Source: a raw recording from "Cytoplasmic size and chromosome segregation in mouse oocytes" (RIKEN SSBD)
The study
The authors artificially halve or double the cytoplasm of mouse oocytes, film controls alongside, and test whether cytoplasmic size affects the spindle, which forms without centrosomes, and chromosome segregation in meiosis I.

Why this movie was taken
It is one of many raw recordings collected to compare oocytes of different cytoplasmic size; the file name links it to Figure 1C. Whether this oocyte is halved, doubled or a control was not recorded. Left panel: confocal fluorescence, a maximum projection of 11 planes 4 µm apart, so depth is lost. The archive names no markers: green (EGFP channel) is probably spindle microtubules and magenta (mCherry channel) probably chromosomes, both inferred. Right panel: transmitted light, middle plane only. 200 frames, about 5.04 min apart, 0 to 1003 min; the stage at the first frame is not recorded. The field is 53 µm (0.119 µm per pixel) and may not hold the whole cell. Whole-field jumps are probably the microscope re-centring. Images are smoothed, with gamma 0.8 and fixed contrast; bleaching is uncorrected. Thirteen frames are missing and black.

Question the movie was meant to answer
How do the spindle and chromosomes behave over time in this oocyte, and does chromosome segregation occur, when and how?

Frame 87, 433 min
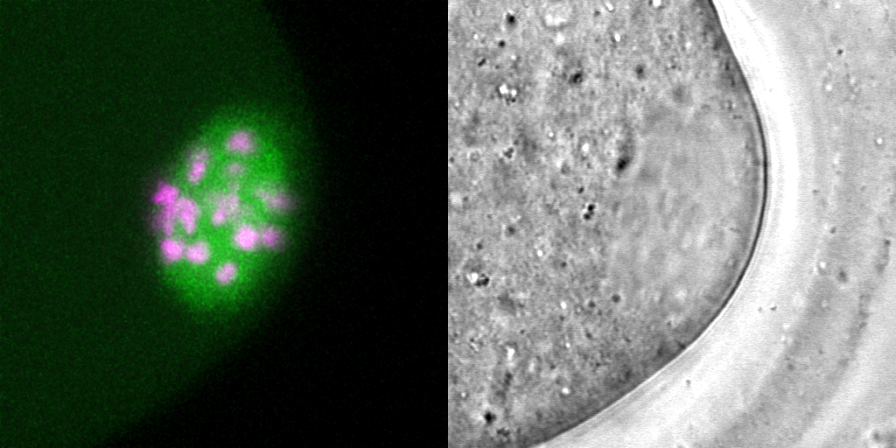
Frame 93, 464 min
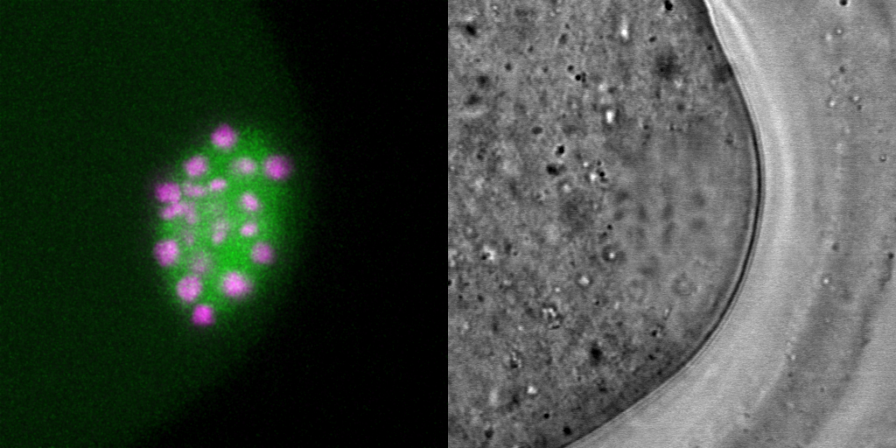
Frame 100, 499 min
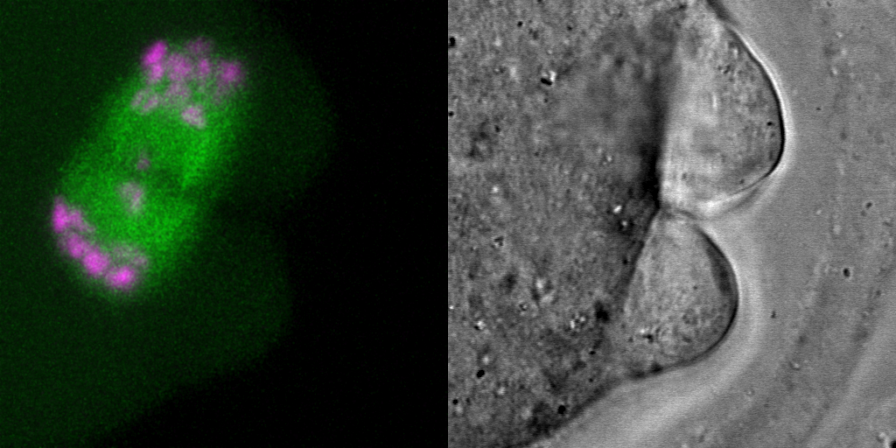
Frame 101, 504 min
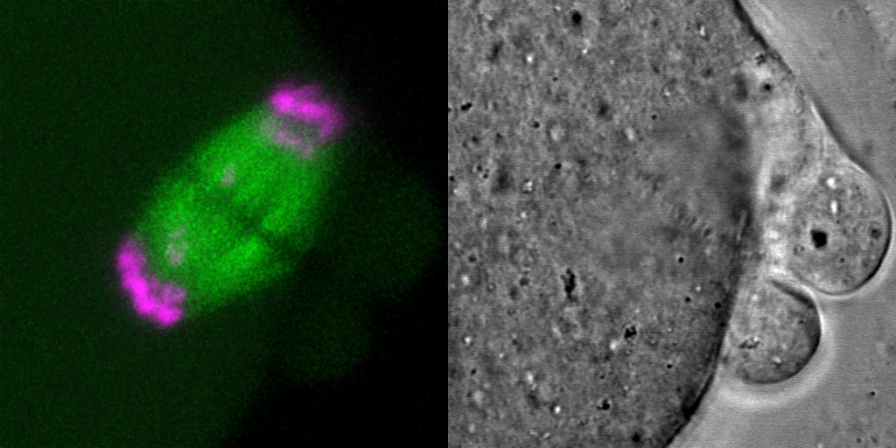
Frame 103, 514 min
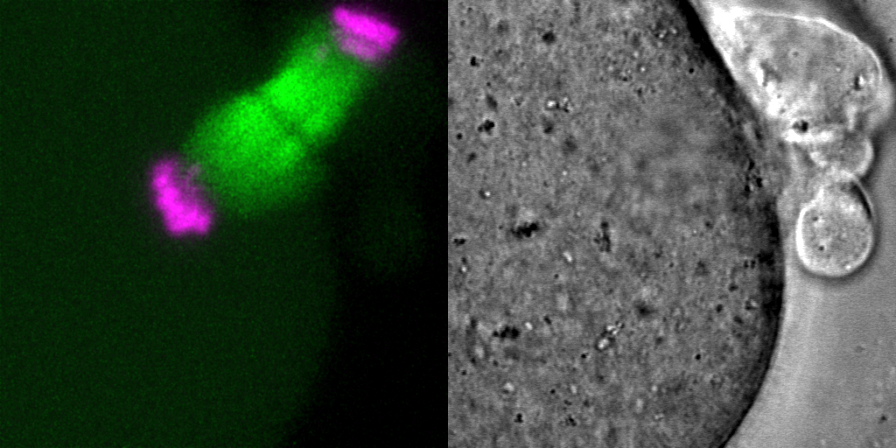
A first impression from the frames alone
Anaphase I starts within minutes of realignment, from a deep band rather than a tight plate. Frames: chromosomes are scattered to the spindle ends at 464 min, still form a band about 12-13 µm deep at 484-489 min, and are separating by 494 min. No thin, sustained metaphase plate is seen. Known: securin and cyclin B1 destruction in mouse meiosis I takes tens of minutes or longer before anaphase, and the oocyte checkpoint tolerates some misaligned chromosomes. Inference: APC/C was probably already active while chromosomes were scattered, so the checkpoint either did not sense the scattering or could no longer stop anaphase. A related possibility is that falling CDK1 activity itself helped loosen alignment. This bears directly on whether cytoplasmic size dilutes the checkpoint signal.

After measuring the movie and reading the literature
Egg chromosomes scatter, regroup loosely, then separate
In one of three dividing mouse eggs, chromosomes repeatedly spread along the spindle and drew together again, and they were pulled apart about half an hour after the last spread, from a loose band, with two briefly lagging behind.

No reporter of securin, cyclin B1, CDK1, checkpoint or kinetochore attachment was filmed. Whether APC/C was active while chromosomes were scattered, and whether the checkpoint failed, cannot be decided here.

Mouse oocytes normally line up their paired chromosomes before pulling partners apart. In one of the three oocytes viewed that divide, L7, alignment was poor to the end. At 464 min chromosomes spanned the spindle (23.2 µm on 21.7 µm), with 7-8 of 19 resolved bodies more than 5 µm from the centre. They drew into a band 12.3 µm deep at 489 min and had separated by 494 min. Two bodies lagged and had joined the masses by 519 min. No frame is missing, and tilt in the projection cannot make the scatter, though it could deepen the final band.

The first reader missed the context. A partial plate existed at 438-444 min and was lost. This was the last of a series: spread peaked 232, 171, 131, 81 and 30 min before anaphase. The last rise was the largest of these, but spreads of similar width came before, so it needs no special trigger such as falling CDK1. Anaphase began in a contracted phase, by chance or because alignment matters; one event cannot tell.

The other movies cut both ways. In the last 45 min neither L31 nor L11 scattered (0 of 2). But L11 did lose and regain alignment more mildly, 136-121 min before anaphase, so the behaviour is not unique to L7. L33 held a plate and did not divide. The 'deep band' is weak as a distinction: final full ranges were 12.3, 11.5 and 11.1 µm in L7, L31 and L11, and published control boxes average 10.7-11.4 µm. At matched thresholds L7 is still 2-3 µm deeper than L31 or L11.

Published kinetics make early APC/C activity likely in any mouse oocyte: securin destruction starts over two hours before separase is active, and cyclin B1 destruction precedes full alignment. That is known, and does not show checkpoint failure: CDK1-bound cyclin B1 is spared until metaphase, and displaced bivalents may be attached. One study finds a robust checkpoint in oocyte halves.

The source abstract already reports that cytoplasmic size limits the prevention of anaphase with misaligned chromosomes. L7 may be the largest of the three dividing cells, but its arcs are unstable and its treatment is unrecorded. The full paper could not be opened.

Verdict: a real event in one cell, and a case of known loose coupling. What remains is group loss and regain of a partial plate within the last 50 min, not met in the passages read.

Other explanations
1. Large cytoplasm weakens the checkpoint (source's model), as the specific cause here: about 25%, untested. For: best arcs give L7 a radius of about 34 µm against 28-29 (L31) and 28-32 (L11), and L7 is the least aligned. Against: treatment unrecorded; n = 3; later L7 arcs give 27-33 µm, overlapping the others.
2. Weak poles or unstable attachment drive the spreading, checkpoint working: about 40%; compatible with 1 and with the main account. For: the repeated cycles and laggards. No marker tests it.
3. Falling CDK1 loosened alignment: about 5%. For: the last rise is the only one above 1.2 µm and lies in the last hour. Against: similar spreads long before; regathering while CDK1 should fall further; no such scatter in the last hour in L31 or L11.
4. Projection or tilt: under 5% for the scatter; about 25% that it exaggerates final depth.
5. Frames 97-98 already early anaphase: about 5%; spread is still falling at 489 min, then SD jumps 3.15 to 6.58 µm.
6. Phototoxicity or reporter load: about 10%, not testable.

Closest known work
Nearest opened: PMC6416240 (passages read). Cyclin B1 destruction begins before alignment is complete; misaligned bivalents are common up to 2 h into it; chromosomes often do not fully congress until 1 h before anaphase. Same: late alignment with APC/C probably active. What is left: group loss and regain of a partial plate inside the last 50 min, in one oocyte, with no reporter.
- PMC8280194 (passages read): securin destruction more than 2 h before separase activity. Same timing logic; no scatter in passages read.
- PMC7125192 (passages read): extra-soft oocytes enter anaphase on time with misaligned chromosomes; bounding box 13.4-14.6 µm against 10.7-11.4 in controls. L7's final 12.3 µm is within about 1 SD of those controls. Differs: cortical tension is changed.
- PMC3898714 (passages read): says a few misaligned chromosomes give a weak checkpoint response, citing Lane 2012, Gui & Homer 2012 and Sebestova 2012 (not opened).
- PMC3969274 (passages read): CDK1 sustains the checkpoint; mechanism only.
- PMC3220673 (passages read): one bivalent keeps the checkpoint active in oocyte halves; speaks against a generally weak checkpoint, at least in small cells.

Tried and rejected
- Final scatter as a unique event: rejected; it is the last of five SD peaks in L7.
- Loss and regain as unique to L7: rejected; L11 rises from SD 3.46 to 4.55 µm, 6 of 20 bodies beyond 5 µm, 136-121 min before anaphase, while its spindle lengthens from 21.8 to 23.7 µm.
- Tilt as the cause of the scatter: rejected for 18.6 µm, not for part of the final depth.
- Threshold dependence: L7 depth at 489 min moves 1.3 µm across thresholds; L11 at frame 80 moves 4.7 µm, so comparisons use matched thresholds.
- Missing or dim frames: none at 87-99.
- Early anaphase misread as a deep band: rejected.
- Measurement control: L33 reads as a 5.4-7.6 µm plate with at most 1 outlier; the code also sees L31's single outlying body.
- Assigning L7 to halved, control or doubled: not secure.
- Laggards as a consequence of scatter: untestable; L31's two frames after first separation are black, L11 shows no comparable isolated laggard.

